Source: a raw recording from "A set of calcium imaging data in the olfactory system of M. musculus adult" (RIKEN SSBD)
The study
Two-photon GCaMP imaging in living mice at several stages of the olfactory system, comparing activity during nasal airflow (natural breathing, artificial sniffing or continuous flow) and during odors at several dilutions.

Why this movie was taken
It is one trial of a concentration series with valeraldehyde and benzaldehyde, made to compare responses across odors and dilutions. Here the odor is benzaldehyde 1:900 (read from the file label) in a tracheotomized mouse under artificial sniffing, one cycle per 0.6 s (inferred). GCaMP3, brighter when calcium rises, is in mitral/tufted cells; the signal is inferred to come from their dendrites in glomeruli. Both panels show the same 509 x 24 µm strip, about 0.66 µm per movie pixel. Top, gray: fluorescence, lightly smoothed. Bottom: dF/F against the mean of 48-53 s, blurred by 4 µm: black no change, red +30%, yellow +80%, white +150% or more, blue -25%, cyan -50%. The 207 frames, 0.106 s apart, each average 3 scans and cover 48.0 to 69.8 s of a 73 s recording. Stimulus times were not recorded; onset near 55 s is inferred from other trials, and offset is unknown. No motion or bleaching correction; detector offset not subtracted.

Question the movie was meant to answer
Does fluorescence change along the strip around the odor period, and if so where, when, in which direction and with what relation to the sniff cycle?

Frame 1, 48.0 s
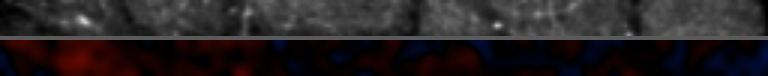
The mitral and tufted cells, the output neurons of the olfactory bulb, are in their pre-odor state, with calcium close to baseline along most of the strip. Each cell usually sends its main dendrite into one glomerulus, where axons of sensory neurons sharing one odorant receptor excite it and local interneurons, largely inhibitory, shape its response. Spikes and synaptic input let calcium into the dendrite, and GCaMP3 reports this as brighter fluorescence, smoothed over some hundreds of milliseconds.

The fine-textured patches separated by dark gaps are probably neighboring glomeruli, the gaps being borders or vessels; the few bright spots could be dendrites or cell bodies filled with indicator.

Because the mouse breathes through its trachea, the pump alone draws air through the nose. Airflow can itself drive some glomeruli, so the trial asks what benzaldehyde adds: excitation, suppression or a change in sniff-locked rhythm, glomerulus by glomerulus.

Only the tissue around the brightest spot, toward one end, stands above its own mean, by roughly 10%, while the rest shows weak, patchy deviations near noise. It may be caught in a sniff-driven or spontaneous calcium rise, but one frame cannot separate these from slight tissue movement.

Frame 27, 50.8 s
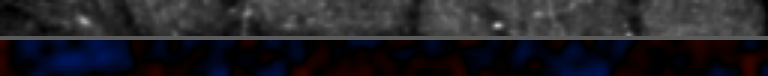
Before odor is expected, the mitral and tufted cell tissue around the bright spot fluctuates once per 0.6 s pump cycle, so the first rise was one beat of a steady rhythm. Its signal is high near 48.6, 49.2, 49.9 and 50.4 s, by roughly 5-10% on average and up to 15% locally, and about as far below its mean between, as at 49.0 and 50.8 s.

The fine-process patch farther along beats in step, about half as strongly, while most other regions stay near noise, arguing against a uniform change in illumination.

Nasal airflow can drive glomeruli because many sensory neurons also respond to air pressure (PMC8007577), and that may be happening here. Yet the tissue around the spot also shifts sideways by about 0.1 µm in the same phase, so small pump-linked movement is at least as likely a cause. Any odor response must exceed this swing.

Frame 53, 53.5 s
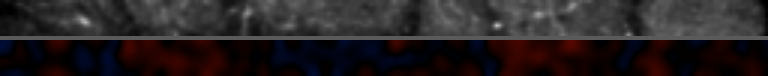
Before odor is expected, the mitral and tufted cell dendrites keep fluctuating around baseline with the 0.6 s pump cycle. The fine-process patch is modestly high near 51.7, 52.2, 52.9 and 53.4 s and low between, always within about 6% of its mean.

The strongest rise, at 51.7 s, lies in the adjoining patch of curved processes that ends at the nearest dark gap, and averages only about 8%. Those processes also look sharper at that moment, so movement through the focal plane could contribute as well as shared airflow drive.

The tissue around the bright spot keeps the same beat. It dips to about 10% below its mean at 52.6 s, returns to baseline at 52.9 s and dips again at 53.1 s, so this is two beats rather than one long low. Its highs have weakened since the start, perhaps from changing input, bleaching or drift. No region shows a sustained response.

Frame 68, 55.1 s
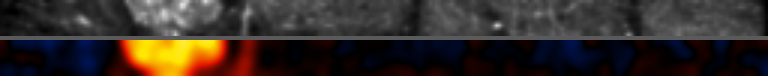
Mitral and tufted cells of one glomerulus, next to the bright-spot tissue, have switched on abruptly. Calcium signal there is near baseline at 54.8 s, starts up at 55.0 s and reaches about 65-85% above baseline at 55.1 s, well beyond any earlier swing. It fills a sharply bounded patch about 70 µm wide, typical of a mouse glomerulus, while nearby structures hold their position and brightness, so movement is unlikely. Benzaldehyde has probably reached the nose and activated sensory neurons carrying this glomerulus's receptor, exciting its dendrites together within part of one sniff. In companion trials at other dilutions and with valeraldehyde this glomerulus switches on at the same point of the pump cycle, about 0.2 s before the bright spot's high, as expected if inhalation delivers the odor.

A thin process across the adjacent gap rises by about 15%, perhaps a dendrite linked to this glomerulus. Other glomeruli show neither clear excitation nor clear suppression yet.

Just before, the fine-process patch was high at 53.5, 54.0 and 54.6 s and lower between, with the bright-spot tissue in step, continuing the 0.6 s beat.

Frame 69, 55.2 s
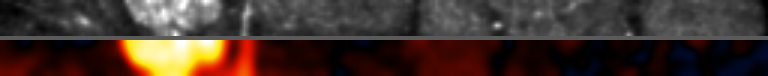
The mitral and tufted cell dendrites in the responding glomerulus are still loading with calcium: the signal climbs to roughly 115-130% above baseline, approaching 150% in its core, within 0.1 s. The patch gets brighter without spreading much, so the drive stays confined to one glomerulus, as expected if its sensory neurons share a receptor that binds benzaldehyde. Since GCaMP3 lags calcium, part of this climb may report spikes already fired.

The thin process across the gap strengthens from about 15% to 35% and stands out in the raw fluorescence. The gap between them rises much less, so scattered light alone is unlikely. The process is probably a dendrite receiving odor drive, though its connection is not visible.

A patch past the next dark gap, and one at the very end of the strip beyond the bright spot, turn weakly positive, by about 10%. This barely exceeds their earlier swings, so it may or may not be the start of an odor response. No glomerulus shows clear suppression.

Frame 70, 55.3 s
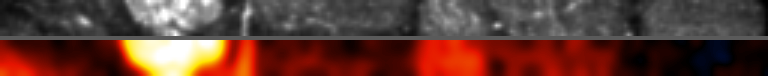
Mitral and tufted cells of a second, probable glomerulus are now joining in: the patch just past the next dark gap jumps from about 10% to 30-35% above baseline in 0.1 s. Its dendrites brighten together in raw fluorescence, with a sharp edge at the gap and a width near 50 µm, so they probably share one sensory input. They trail the first glomerulus by about 0.2 s, as expected if their receptor binds benzaldehyde more weakly, although slower local circuits could also delay them.

At the very end of the strip, beyond the bright spot, a patch cut off by the image edge climbs with it to about 30%. It is probably the rim of a third glomerulus: it hardly beat with the pump before, so this is not the ordinary sniff swing. The bright-spot tissue beside it reaches only 5-10%, within its usual beat, and the fine-process patch about 15%.

The first glomerulus now reaches 150% or more across much of its core, where the display saturates, while the thin process rises to about 45%. No glomerulus shows clear suppression.

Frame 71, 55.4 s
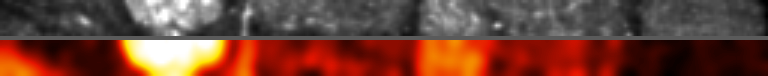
Mitral and tufted cells of the second probable glomerulus are still gaining calcium, from about 30-35% to 50% above baseline, and the cut-off patch at the strip's end reaches 45-55%. Both now far exceed their pre-odor swings and keep climbing when the airflow-linked rhythm, with a high due near 55.2 s, should be turning down. This strengthens the case for a true odor response over an ordinary sniff response. The bright-spot tissue beside the end patch stays near its usual beat.

A weaker rise, to about 15-25%, now covers the tissue between the thin process and the second glomerulus, as well as the fine-process patch. It is patchy and only about 5% in the far end region, so a uniform brightness change is unlikely. Benzaldehyde may be weakly driving more glomeruli, but out-of-focus light from active dendrites above or below could contribute.

The first glomerulus stays saturated within almost unchanged borders, and the thin process holds near 45%. No glomerulus shows clear suppression.

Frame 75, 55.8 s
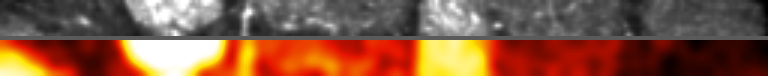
Mitral and tufted cells of the second probable glomerulus are taking up calcium in steps, probably one per sniff. After the first climb their signal pauses near 50% until 55.6 s, then jumps to about 80% at 55.7 s and 105% at 55.8 s. The second step comes 0.4-0.5 s after the first, close to the 0.6 s cycle. Each inhalation probably delivers a new burst of sensory input before GCaMP3 has decayed, so the responses add up.

The tissue between the thin process and this glomerulus dips slightly, then rises to about 40%, which now favors weak odor drive there too. The thin process reaches about 75%. The cut-off patch at the strip's end climbs without the pause, also to about 105%, so timing differs between glomeruli.

The fine-process patch eases and returns to about 20%, never falling back to its pre-odor range, so odor is probably driving it as well. A brief dip at the bright spot follows that tissue's usual beat and is probably movement, not suppression. The first glomerulus stays saturated, hiding any rhythm.

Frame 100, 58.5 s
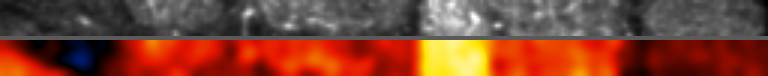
Mitral and tufted cells of the first glomerulus are losing their response while those of the second hold theirs. Calcium signal in the first stays saturated until about 56.5 s, then falls in sniff-timed steps: a low near 80% at 57.3 s, 50% at 57.8 s, a rebound to 70% at 58.1 s and 30-35% at 58.5 s. The second stays near 100-125%, so bleaching or a shared focus change cannot easily explain the loss. The earliest, strongest-driven sensory neurons have probably adapted, or local inhibition has built up; separate affinities could also matter if odor is declining. The cut-off end patch fades from about 110% to 40%.

The tissue between the thin process and second glomerulus beats clearly with each sniff. It peaks near 55-60% at 56.6 s, almost as high at 57.1 s, then at 50% and 40%. It barely beat before odor, so its rhythm is probably sniff-timed input. The fine-process patch reaches about 30% by 55.9 s and 40% at 58.4 s, with a low every 0.6 s, which favors odor drive there too.

The bright-spot tissue keeps its old beat, dipping locally by 5-10%, so suppression is unlikely.

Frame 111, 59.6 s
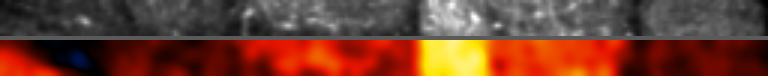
Mitral and tufted cells of the first glomerulus have nearly stopped responding while those of the second remain strongly driven. As the first response fades, its sniff rhythm continues: calcium signal rebounds to about 45% above baseline at 58.6 s, dips, recovers only to about 25% at 59.2 s, then sinks below 10% by 59.6 s. Each sniff probably still excites these dendrites, but less each time. In a companion trial at 1:8100 the same glomerulus stays strongly active past 61 s, so the loss is faster at the higher concentration. That favors adaptation of its sensory neurons, as reported for strong or prolonged odors (PMC4585128), or growing inhibition, over weak affinity for a falling odor.

The tissue between the thin process and the second glomerulus beats later, low at 58.7 and 59.2 s and high at 58.9 and 59.5 s, about 0.2-0.3 s after the first glomerulus, perhaps because its input arrives later in the sniff. Its processes sharpen at the highs, but this tissue barely beat before odor, so focus shifts alone are a poor explanation; active dendrites would also stand out more.

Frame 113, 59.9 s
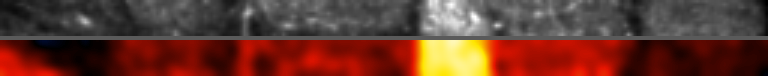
Mitral and tufted cells of the first glomerulus show a third, smaller rebound: calcium signal rises from just under 10% above baseline to about 13% by 59.9 s. After rebounds of about 45% at 58.6 s and 25% at 59.2 s, this fits a sniff-timed input that weakens each cycle, although the latest step is small enough to be partly noise.

Meanwhile the weakly driven tissue falls between sniff-driven inputs. The region between the thin process and the second glomerulus drops from nearly 30% to about 20%, its highs still lagging the first glomerulus, and the fine-process patch falls from nearly 40% to 25%. The thin process rises slightly to just over 20%, so it now stands out from its neighbors.

The bright spot's weak dip nearly vanishes here, just before the neighboring tissue is due to rise. The spot has kept the same phase since before odor, so it marks the pump cycle rather than odor drive.

The second glomerulus stays near 105%, so strong drive continues there.

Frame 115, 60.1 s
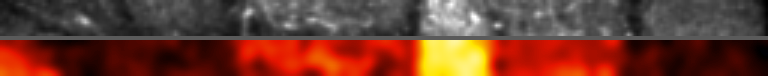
Mitral and tufted cells in the weakly driven tissue between the thin process and the second glomerulus are rising into another sniff-timed high. Their calcium signal climbs from about 18% to 30% above baseline within 0.2 s, up to 45% in places, while the first glomerulus slips to 5-10%. After highs at 58.9 and 59.5 s, this is a third delayed beat on the 0.6 s cycle, so later sensory input within each sniff remains likely. Curved processes look sharper again, so small pump-linked focus shifts may add to it.

The thin process rises slightly, to about 25%, while the first glomerulus falls, and the cut-off end patch rises with it to about 35%. Over the odor response the thin process follows that end patch most closely. It need not belong to the first glomerulus: in a companion valeraldehyde trial that glomerulus responds fully while the process hardly does. Nor need it belong to the neighboring tissue, which responds little to 1:8100 benzaldehyde when the process brightens well. It is probably a dendrite with its own input.

The fine-process patch barely changes near 25%. The second glomerulus holds near 100%, giving no sign of odor offset.

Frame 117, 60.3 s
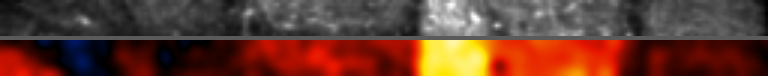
Mitral and tufted cells in the two weakly driven areas are now at different points in the sniff. In the tissue between the thin process and the second glomerulus, calcium signal holds at 60.2 s, then falls from just under 30% to about 20% above baseline. The fine-process patch instead rises from about 25% to nearly 40%, roughly 0.6 s after its last high. Inputs to the two areas probably peak at different times within each cycle. Before odor the fine-process patch beat together with the bright spot; during odor it lags by about 0.2 s, a shift that a fixed pump-linked tilt would not produce by itself.

The thin process drops to about 13% and the cut-off end patch to about 25%, again together.

The dip around the bright spot returns, to roughly 5% below baseline, and the spot itself dims. It does this at the same phase as before odor, so movement is likelier than suppression.

The first glomerulus stays near baseline. The second still holds near 100%, so odor offset is not apparent.

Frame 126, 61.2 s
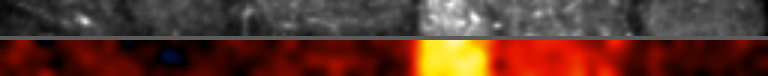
Mitral and tufted cells in the weakly driven tissue between the thin process and the second glomerulus pass through one more sniff-timed high, then sink lower than in their recent troughs. Their calcium signal climbs to nearly 30% above baseline at 60.7 s, about 0.6 s after the last beat, and falls to about 10% by 61.2 s. The thin process falls with it from about 20% to 6%, and the cut-off end patch fades from about 35% to 10%.

The second glomerulus eases only slightly, to about 90-100%, so its dendrites are still active. Weaker responses may be adapting or being inhibited, or odor may be ending. In companion trials at weaker dilutions the strong responses last until just after 61 s and then collapse, so the odor is probably being switched off about now.

The dip around the bright spot vanishes by 60.5 s and keeps flickering with the pump. This cycle-locked change argues against sustained suppression. The first glomerulus is at baseline, apart from a small spot slightly below it.

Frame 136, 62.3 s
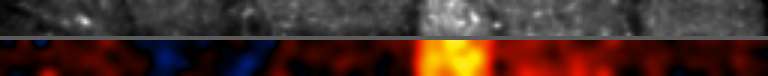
Mitral and tufted cells of the second glomerulus are losing part of their response. Calcium signal holds near 90-95% above baseline until 61.7 s, then falls to about 70% by 62.3 s, in both halves of the patch alike.

The other responses also shrink. The fine-process patch drops from a high near 32% at 61.5 s to about 17%, with a small rebound at 62.1 s. The tissue between the thin process and second glomerulus does not rise for the beat due near 61.3 s, and settles near 5%. The cut-off end patch reaches baseline by 61.5 s. This shared decline, at the time when responses end in companion trials, makes odor offset likely. GCaMP3's own decay takes only a fraction of a second (PMC4429559), so the second glomerulus is probably still being excited.

The thin process crosses below baseline at 61.5 s and stays about 5-8% under it. Inhibition after strong excitation is plausible, since the same undershoot follows its response to 1:8100 benzaldehyde; slow drift is less likely but not excluded. The first glomerulus averages baseline, with only small parts 5-8% below.

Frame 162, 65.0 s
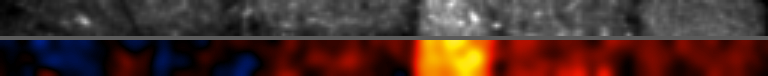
Mitral and tufted cells of the second glomerulus have settled on a lower plateau and now beat with every sniff. Their calcium signal swings between lows of about 45-60% above baseline, at 62.5, 63.0, 63.6, 64.2 and 64.7 s, and highs of about 65-75%, at 62.7, 63.3, 63.9, 64.5 and 65.0 s. If odor ended near 61.2 s, as companion trials suggest, residual benzaldehyde in the nose or tubing may still reach this sensitive glomerulus with each inhalation. At 1:8100 it also outlasts its neighbors, but only until about 65 s. Prolonged local excitation is possible, though it would not by itself explain the sniff timing.

The fine-process patch and the far end region beat in step, near 10-18% and 5-14%. The bright-spot tissue beats oppositely, at the phase it has kept since before odor. The second glomerulus and fine-process patch have changed phase relative to it, so tilt alone does not explain them.

The thin process remains about 5-10% below baseline with no clear recovery, leaving inhibition and drift unresolved; the first glomerulus averages baseline.

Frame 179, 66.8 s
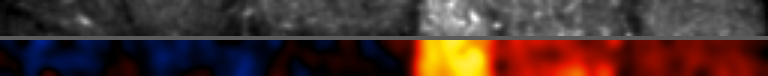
Mitral and tufted cells of the second glomerulus hold their plateau and keep beating with the sniff. Their calcium signal is higher at 65.0, 65.7, 66.2 and 66.8 s (about 70-85% above baseline) and lower between (about 60-70%), on the 0.6 s cycle. The plateau has not declined since 63 s; if anything it is slightly higher. Renewed input each sniff probably sustains it.

The fine-process patch beats in step and reaches 20-25% at 66.8 s, as does the far end region at about 14%, while the bright-spot tissue beats oppositely, above baseline at 65.5 and 66.0 s and slightly below at 66.8 s. The bright spot's constant phase fits movement; the others have moved to this phase since odor began, which fits sniff-timed input better, though movement may add to it.

The thin process stays about 7-8% below baseline. The first glomerulus is within a few percent of it, no more than its swings before odor. With the fine-process patch rising, uniform bleaching cannot explain the thin process's loss; inhibition and local drift remain possible.

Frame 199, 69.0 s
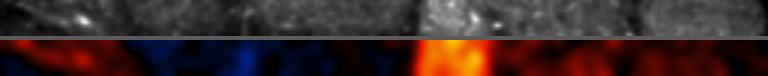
Mitral and tufted cells of the second glomerulus remain strongly driven, still beating with the sniff about 14 s after the first response. Their calcium signal returns to about 75-80% above baseline at 67.5 and 68.1 s and 70% at 68.6 s. Sensory input is therefore probably still arriving with each cycle, although a self-sustained response that pump movement modulates is not excluded. The low at 69.0 s, about 52%, is the deepest of this stretch, but one trough cannot show that the drive is ending.

The fine-process patch beats in step, falling from just over 20% at 68.6 s to about 8% at 69.0 s, and the far end region does the same on a smaller scale. The bright-spot tissue opposes them, moving from about 3% below baseline to 11% above as the process holding the spot sharpens. Movement probably explains the bright spot; the others beat in step with it, or hardly at all, before odor, so their present opposite timing is probably partly neural.

The thin process stays about 7-10% below baseline through both phases. A sniff-locked focus shift alone cannot explain this; inhibition or slow drift could. The first glomerulus is within 2% of baseline on average.

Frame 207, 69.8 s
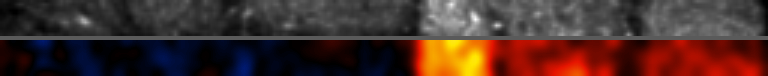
Mitral and tufted cells of the second glomerulus finish the movie still driven and beating with the sniff. Their calcium signal recovers to about 67% above baseline at 69.3 s, falls to roughly 45% at 69.5 s and returns to 64% by 69.8 s, so the low at 69.0 s was not the drive ending. Residual odor may still reach the nose, but without an offset mark a self-sustained response remains possible.

The fine-process patch beats in step, reaching about 20%. The far end region, which has beaten in step at 5-15%, reaches about 18% in the very last frame, too brief to call a new response. The bright-spot tissue moves oppositely, above baseline at 69.0 and 69.5 s and slightly below at 69.3 and 69.8 s. Movement fits the bright spot best, while sniff-timed input probably contributes to the others.

The thin process stays about 7% below baseline without recovering, and the first glomerulus is near it. Benzaldehyde thus probably evoked transient excitation in one glomerulus and long-lasting excitation in another, while true suppression remains unproven.

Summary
Mitral and tufted cells receive odor input in glomeruli, where sensory neurons sharing one receptor excite their dendrites and local interneurons shape the response. GCaMP3 reports the resulting calcium. Before about 55 s, the bright-spot tissue and the fine-process patch fluctuated by about 10% or less, once per 0.6 s pump cycle. At 55.0-55.1 s the first probable glomerulus switched on, reaching 150% in its core by 55.3 s. The second followed about 0.2 s later and climbed in two steps to 105% by 55.8 s. A patch cut off at the strip's end, separate from the bright spot, rose with it to about 110%, and other tissue responded more weakly.

The first glomerulus began falling after 56.5 s and was below 10% by 59.6 s, its rebounds shrinking. The second held about 95-125% until about 61 s, then eased to a beating plateau of about 45-85% that outlasted the movie. At 1:8100 the first glomerulus instead stayed on until just after 61 s, so its early loss here is concentration-dependent and probably occurred while odor was still present. Sensory adaptation, known for strong or prolonged odors (PMC4585128), or inhibition could cause it.

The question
The movie answers largely yes. Fluorescence changes, mostly upward, in discrete patches: 55.0-55.3 s shows the first glomerulus switching on, 55.3-55.8 s the second joining, and 59.6 s one nearly silent while the other stays strong. Onset falls at the same pump phase in this and two companion trials, which fits inhaled odor, though stimulus times are inferred and no blank-air trial was examined. A shared drop near 61.2-62 s probably marks odor offset. Below-baseline signal in the thin process is only about 5-10%, as at 62.3 and 69.8 s, and the first glomerulus lies within its earlier swings, so suppression is not proven. Beats at 0.6 s run through the whole movie. The bright spot keeps one phase throughout, as movement would. The tissue between the thin process and second glomerulus barely beats before odor but swings by about 9% either way during it, and the fine-process patch and second glomerulus change phase, so part of the rhythm is probably neural. Without a pump trace the shares cannot be measured.

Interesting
First, glomeruli about 180 µm apart, center to center, gave transient and sustained responses. The weaker dilution sustains the first and shortens the second's afterresponse. I am confident of the difference and fairly confident that concentration matters, unsure of the cause. Imaging sensory terminals and mitral/tufted dendrites in the same glomeruli across dilutions would show whether input also fades; blocking GABA receptors would test inhibition.

Second, the second glomerulus outlasts the probable odor offset by more than 8 s, still beating with the sniff. Residual odor could keep a sensitive glomerulus driven, or local excitation could persist while airflow modulates it. Confidence is moderate; stopping the pump or flushing the nose with clean air after offset would decide.

Third, the thin process follows neither the first glomerulus nor the neighboring tissue across odors, and after both benzaldehyde trials examined it sinks about 5-10% below baseline. It may be a dendrite with its own input and an inhibitory aftereffect. Confidence is low to moderate; sparse labeling and tracing, with recordings synchronized to the pump, would identify its glomerulus and timing.

